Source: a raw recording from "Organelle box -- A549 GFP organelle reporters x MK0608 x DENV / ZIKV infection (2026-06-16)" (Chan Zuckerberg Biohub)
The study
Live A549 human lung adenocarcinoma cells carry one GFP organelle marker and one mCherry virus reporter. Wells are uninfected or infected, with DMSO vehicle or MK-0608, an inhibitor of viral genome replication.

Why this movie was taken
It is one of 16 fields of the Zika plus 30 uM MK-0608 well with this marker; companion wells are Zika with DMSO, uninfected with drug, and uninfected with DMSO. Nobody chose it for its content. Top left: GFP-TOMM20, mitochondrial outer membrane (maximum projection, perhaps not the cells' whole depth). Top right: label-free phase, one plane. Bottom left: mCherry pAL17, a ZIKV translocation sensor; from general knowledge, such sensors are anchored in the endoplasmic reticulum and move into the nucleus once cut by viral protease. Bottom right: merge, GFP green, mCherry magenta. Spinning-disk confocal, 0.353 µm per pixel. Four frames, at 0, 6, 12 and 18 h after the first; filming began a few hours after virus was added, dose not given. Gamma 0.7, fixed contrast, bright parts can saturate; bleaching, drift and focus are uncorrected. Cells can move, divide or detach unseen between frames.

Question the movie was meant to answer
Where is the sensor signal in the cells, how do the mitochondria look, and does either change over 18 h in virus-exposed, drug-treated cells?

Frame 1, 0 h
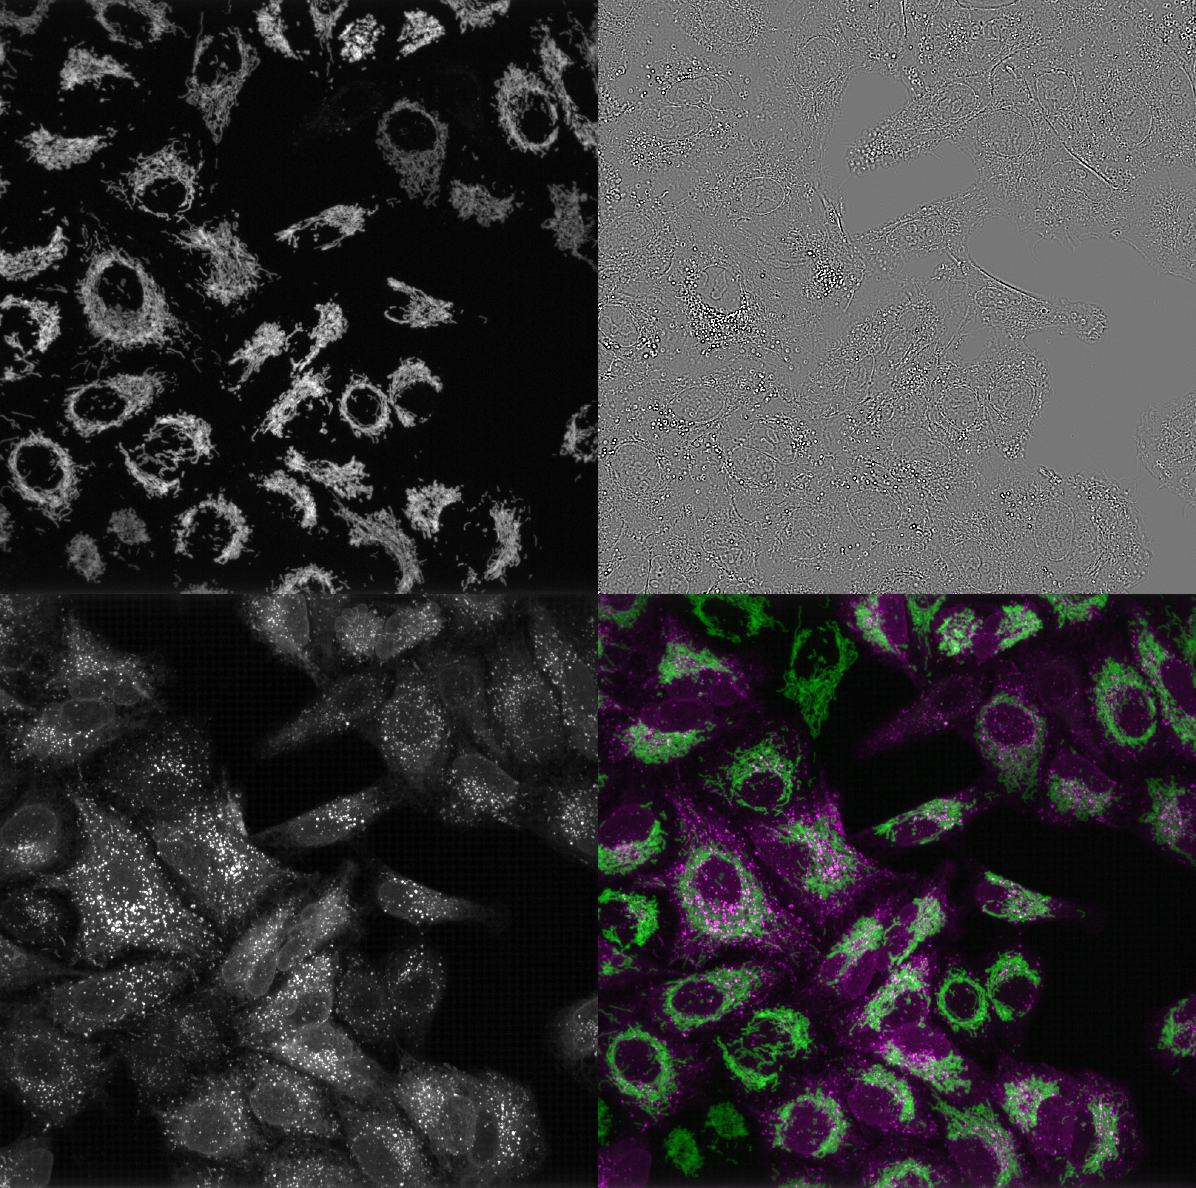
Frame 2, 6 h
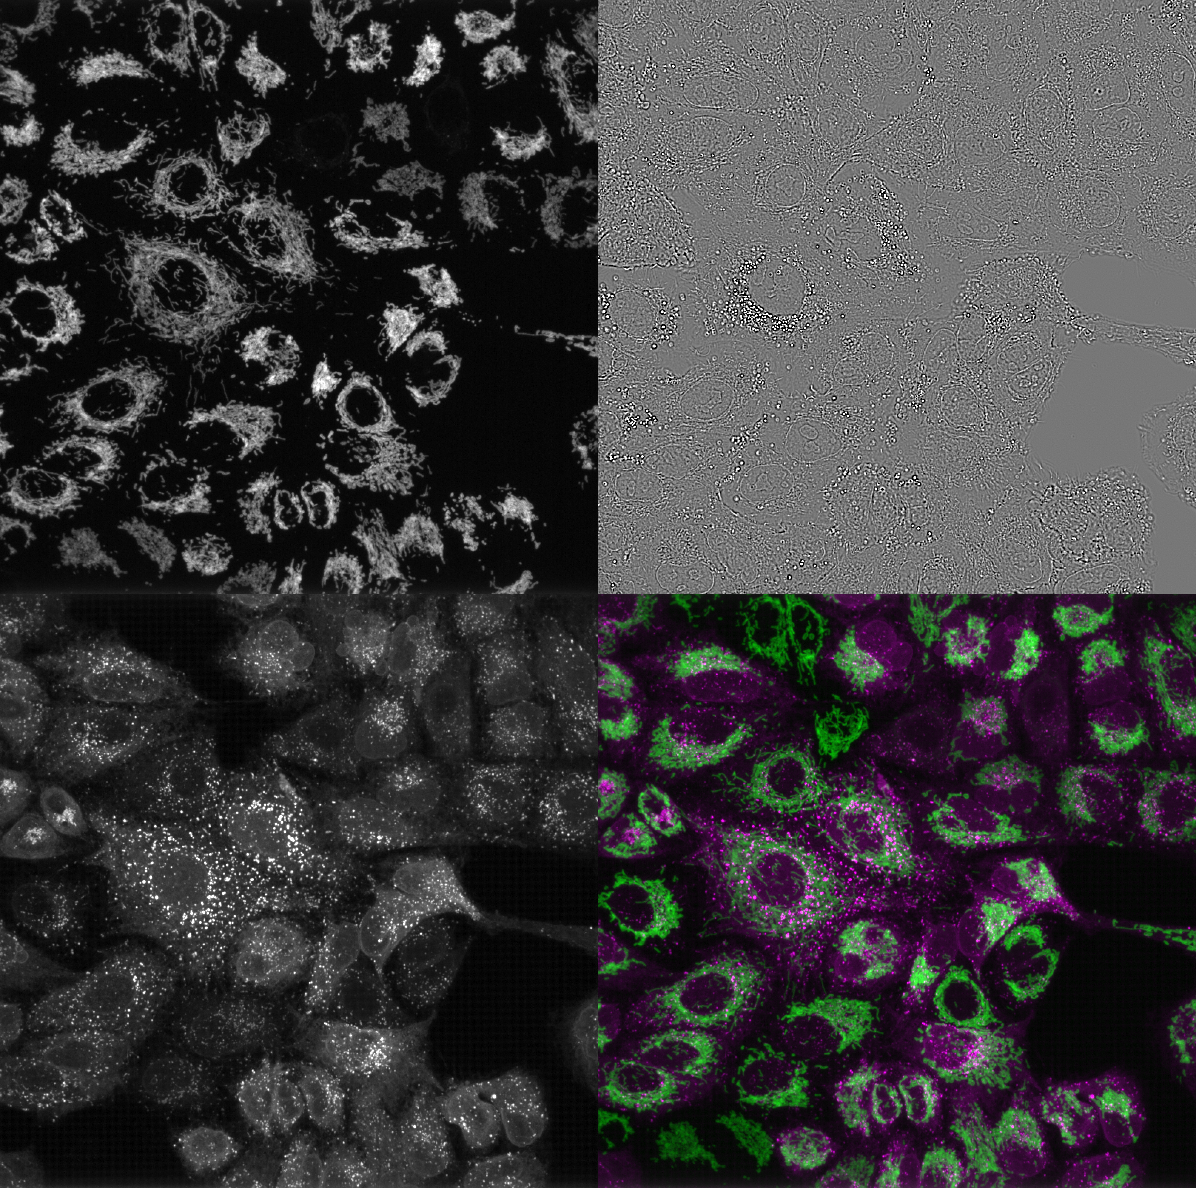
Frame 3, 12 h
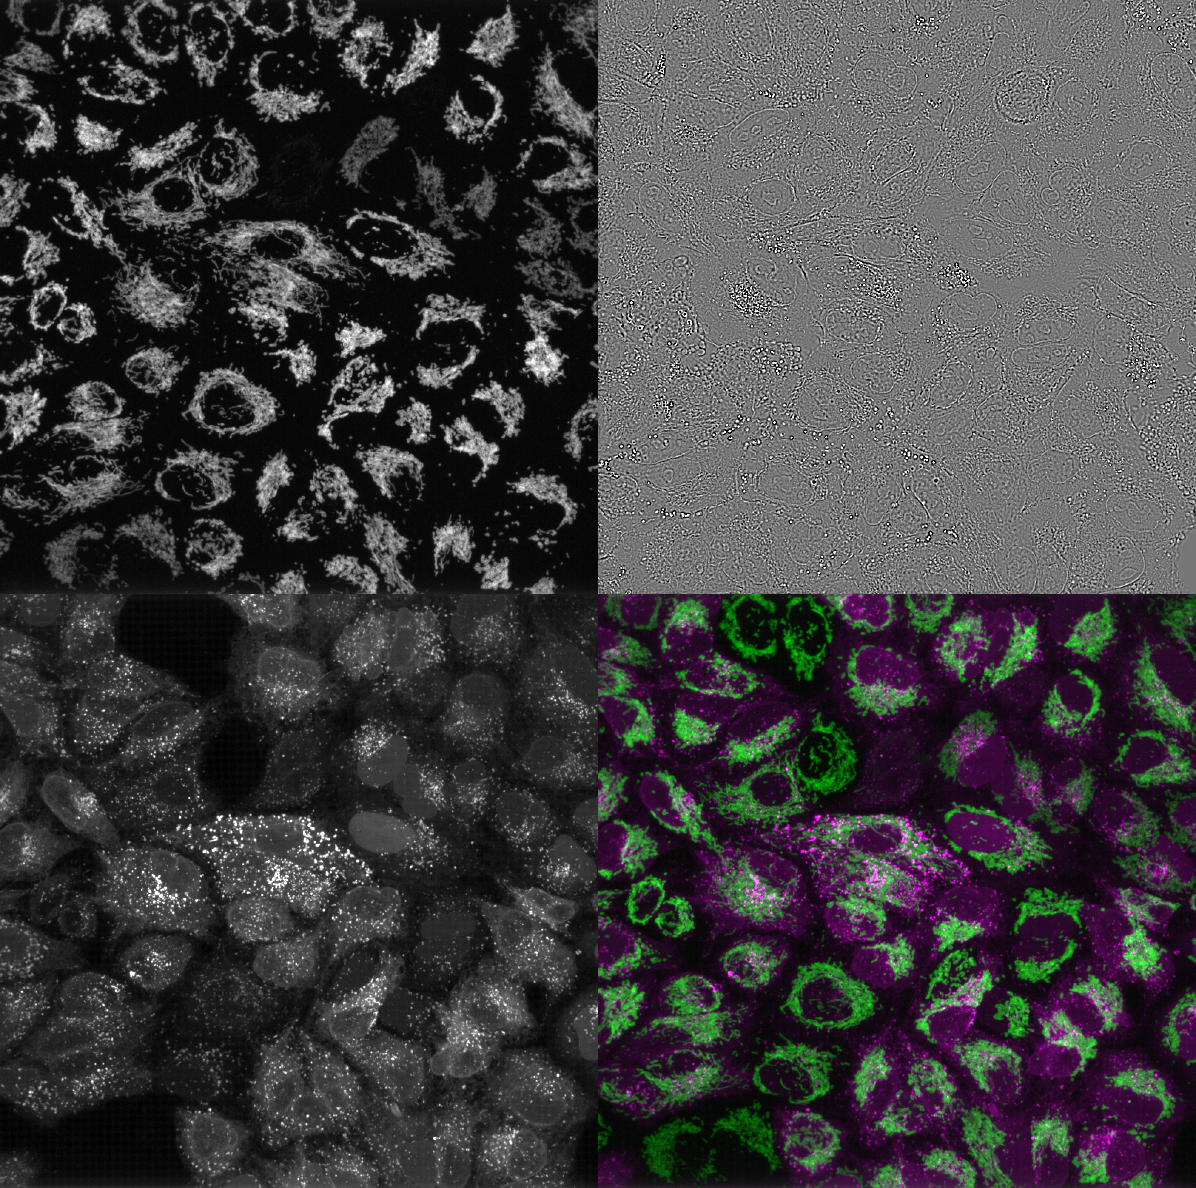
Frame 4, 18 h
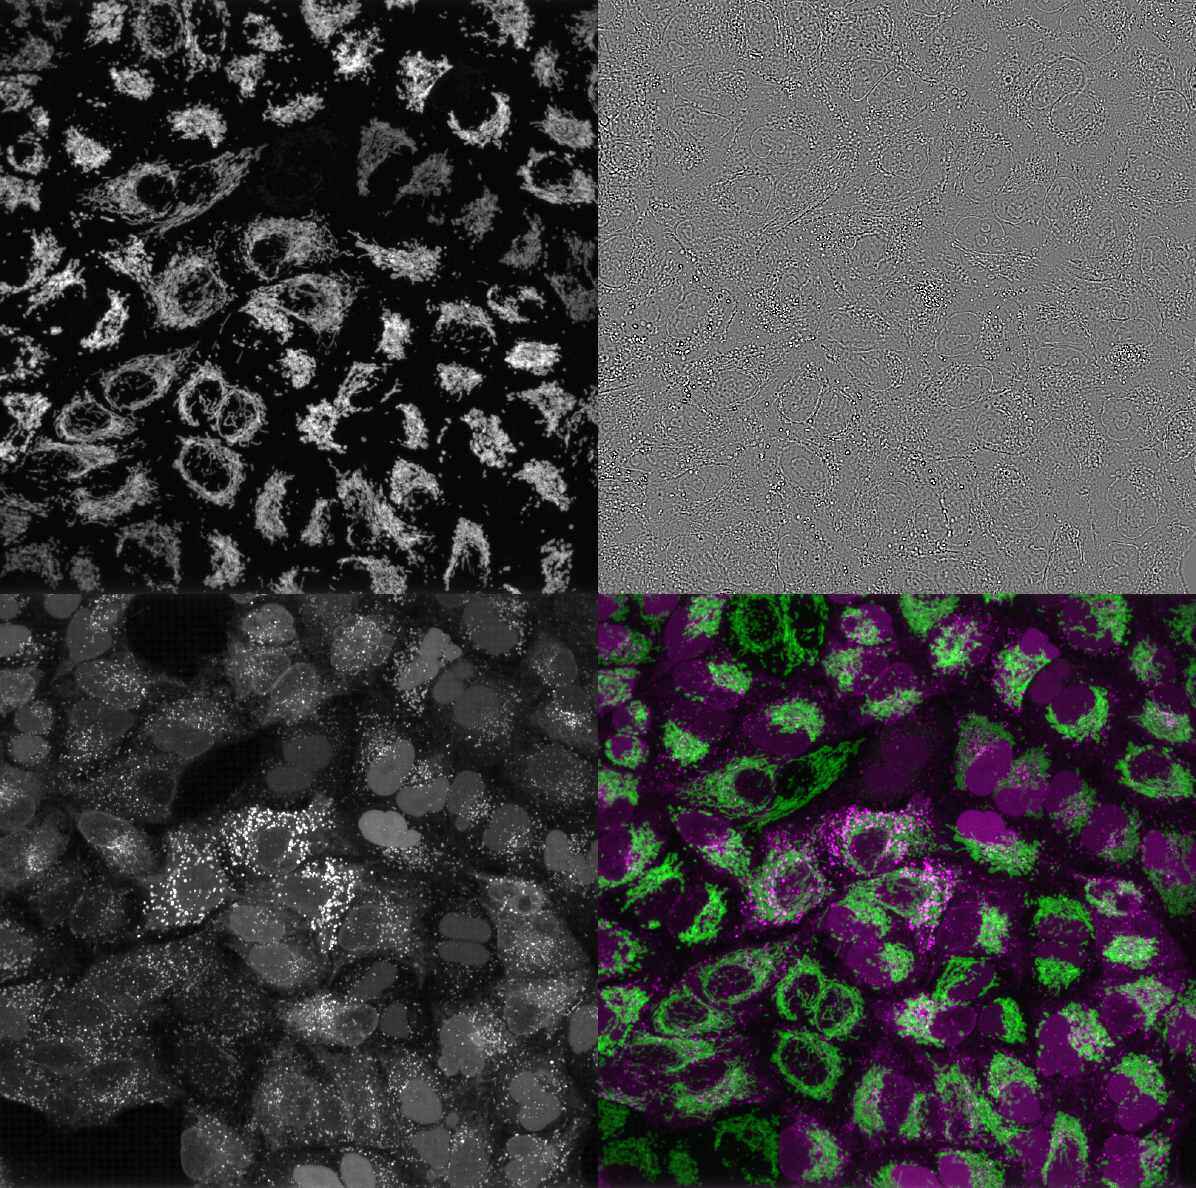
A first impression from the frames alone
Late sensor translocation despite 30 uM MK-0608. Seen: one persuasive sensor-rich nucleus at 12 h becomes at least 15 at 18 h. In the oval nucleus, probably the same cell, signal nearly doubles while its cytoplasm dims, as if an existing cytoplasmic pool moved in. Known: the drug blocks genome copying, not protease, so translation of incoming RNA can still yield some protease. Inference: either replication escapes a late or incomplete block, or protease from input genomes slowly accumulates past a threshold. The steep 12 to 18 h rise fits escape or threshold cleavage, but four frames cannot separate these.

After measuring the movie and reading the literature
Zika sensor activates late despite the replication inhibitor
In two of two Zika-exposed fields given a drug meant to stop the virus copying its genome, the infection sensor still filled dozens of nuclei by 18 h, later and more weakly than in the one infected field without drug; why it did so was not tested.

What cannot be settled comes first: no viral RNA, protease inhibitor, uncleavable sensor or second vehicle well or field was available. Mechanism is therefore inference, and the effect of the drug rests on one well per condition.

What is seen is clear. In Zika-exposed A549 cells with 30 µM MK-0608, the sensor begins in cytoplasmic puncta and around the nuclear rim, and by 18 h fills many nuclei evenly. Counting smooth regions at least twice as bright as their surroundings gives 0, 0, 3 and 28 over the four frames, and 0, 0, 3 and 43 in a second field of the well. Of 23 regions matched by position between 12 and 18 h in these two fields, 21 brighten and 17 have dimmer surroundings; in uninfected fields only 19 of 41 brighten. This fits movement of an existing pool, although 6 of 23 surroundings do not dim. The oval nucleus rises from 184 to 317.

Three of three uninfected fields, two with drug and one crowded among these, stay at 0-2. Crowding, drug alone, bleaching and display are poor explanations. Projection through the cell would put cytoplasmic signal over nuclei, but equally in uninfected cells, and would not produce this increase.

The one vehicle field jumps a frame earlier: 0, 1, 30, 39. Strong filling (ratio above 3) at 12 h is seen in 28 regions there, against 1 and 0 with drug; at 18 h, 37 against 15 and 25. The finding is better stated as delayed and weaker translocation. Against a clean 6 h delay, looser detection finds 13-24 regions already at 12 h in the second drug field, against 33-34 in vehicle. By 18 h the number of responders overlaps vehicle's.

The likeliest cause is leaky replication. In Vero cells this compound half-inhibits Zika at 1.3-20 µM, depending on assay, and cuts RNA 1.7 log at 22 µM, though 11 µM almost abolished antigen there, which counts somewhat against. Protease from incoming genomes remains possible: yellow fever virus makes such protein early, with a plateau by 7 h, but stable protease could keep cutting. A steep rise does not discriminate, since vehicle rises as steeply.

Protease sensors turning on at about 9.5 h in Zika-infected A549 cells are published (PMC5850402), as is partial inhibition by this drug (PMC4862633). Only their pairing is new among what I opened. The result is real and virus-dependent in the fields counted, and largely what incomplete inhibition predicts.

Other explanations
1. Protease from incoming genomes, accumulating past a threshold, without replication. For: no drug failure needed; near-vehicle responder counts at 18 h fit it. Against: in yellow fever virus, luciferase from incoming genomes plateaus by 7 h; but it persists to 24 h, and stable protease could keep cutting. About 20%, not excluded. The first reader's steep-rise argument does not discriminate, since vehicle jumps as steeply (1 to 30).
2. Late drug addition or poor drug activation in A549: a form of incomplete block, included in the 70%. In Vero cells potency held when drug was added up to about 10 h after infection, at a much higher 178 µM.
3. Drug without effect in this well, the lag being a dose or density difference between wells. One well each; about 20% for the delay, and it leaves translocation itself intact.
4. Crowding, drug toxicity or nuclear leakage without virus. Uninfected drug-treated fields, including crowded B5_8, stay negative. Below 3%; stress caused by infection itself is not excluded.
5. Projection, bleaching, saturation, focus or display: below 2%; fixed contrast and the same processing leave 3 of 3 uninfected fields negative.

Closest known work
PMC5850402 (nearest; passages opened): Zika-cleavable NLS-GFP reporter in A549, first nuclear signal about 9.5 h after infection at MOI 10, none in mock. Same cell line, virus and principle; no polymerase inhibitor in the passages read, antiviral screening only suggested.
PMC4862633 (opened): 7DMA (MK-0608) inhibits Zika dose-dependently in Vero cells and delays disease in mice. Same drug and virus; no live single-cell sensor.
PMC9640912 (opened): ER-anchored NLS reporter, dengue in U2OS, onset ~8 h, half maximum ~14 h, none in mock; no drug in passages read.
PMC7157815 (opened): yellow fever virus, incoming-genome translation insensitive to a replication inhibitor, plateau by 7 h.
PMC7851548: not openable.
Left as new: only the pairing, a live Zika sensor in A549 under this drug, showing delayed and weaker filling in two fields.

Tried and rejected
First blob detector missed most lobed or touching filled nuclei: 13 in the main movie at 18 h. Looser flat-region detector gave 4-12 false regions per uninfected frame at ratio >1.6. Three flatness settings and three ratio cut-offs were then compared: infected 18 h frames exceed uninfected ones at all of them, but the 12 h drug-vehicle gap narrows at loose settings. Correlation for field overlap and frame registration was unusable. The oval cell could not be securely traced to 0 or 6 h. Nuclear lobing looked stronger in vehicle but occurs in early and uninfected frames and was not measured.

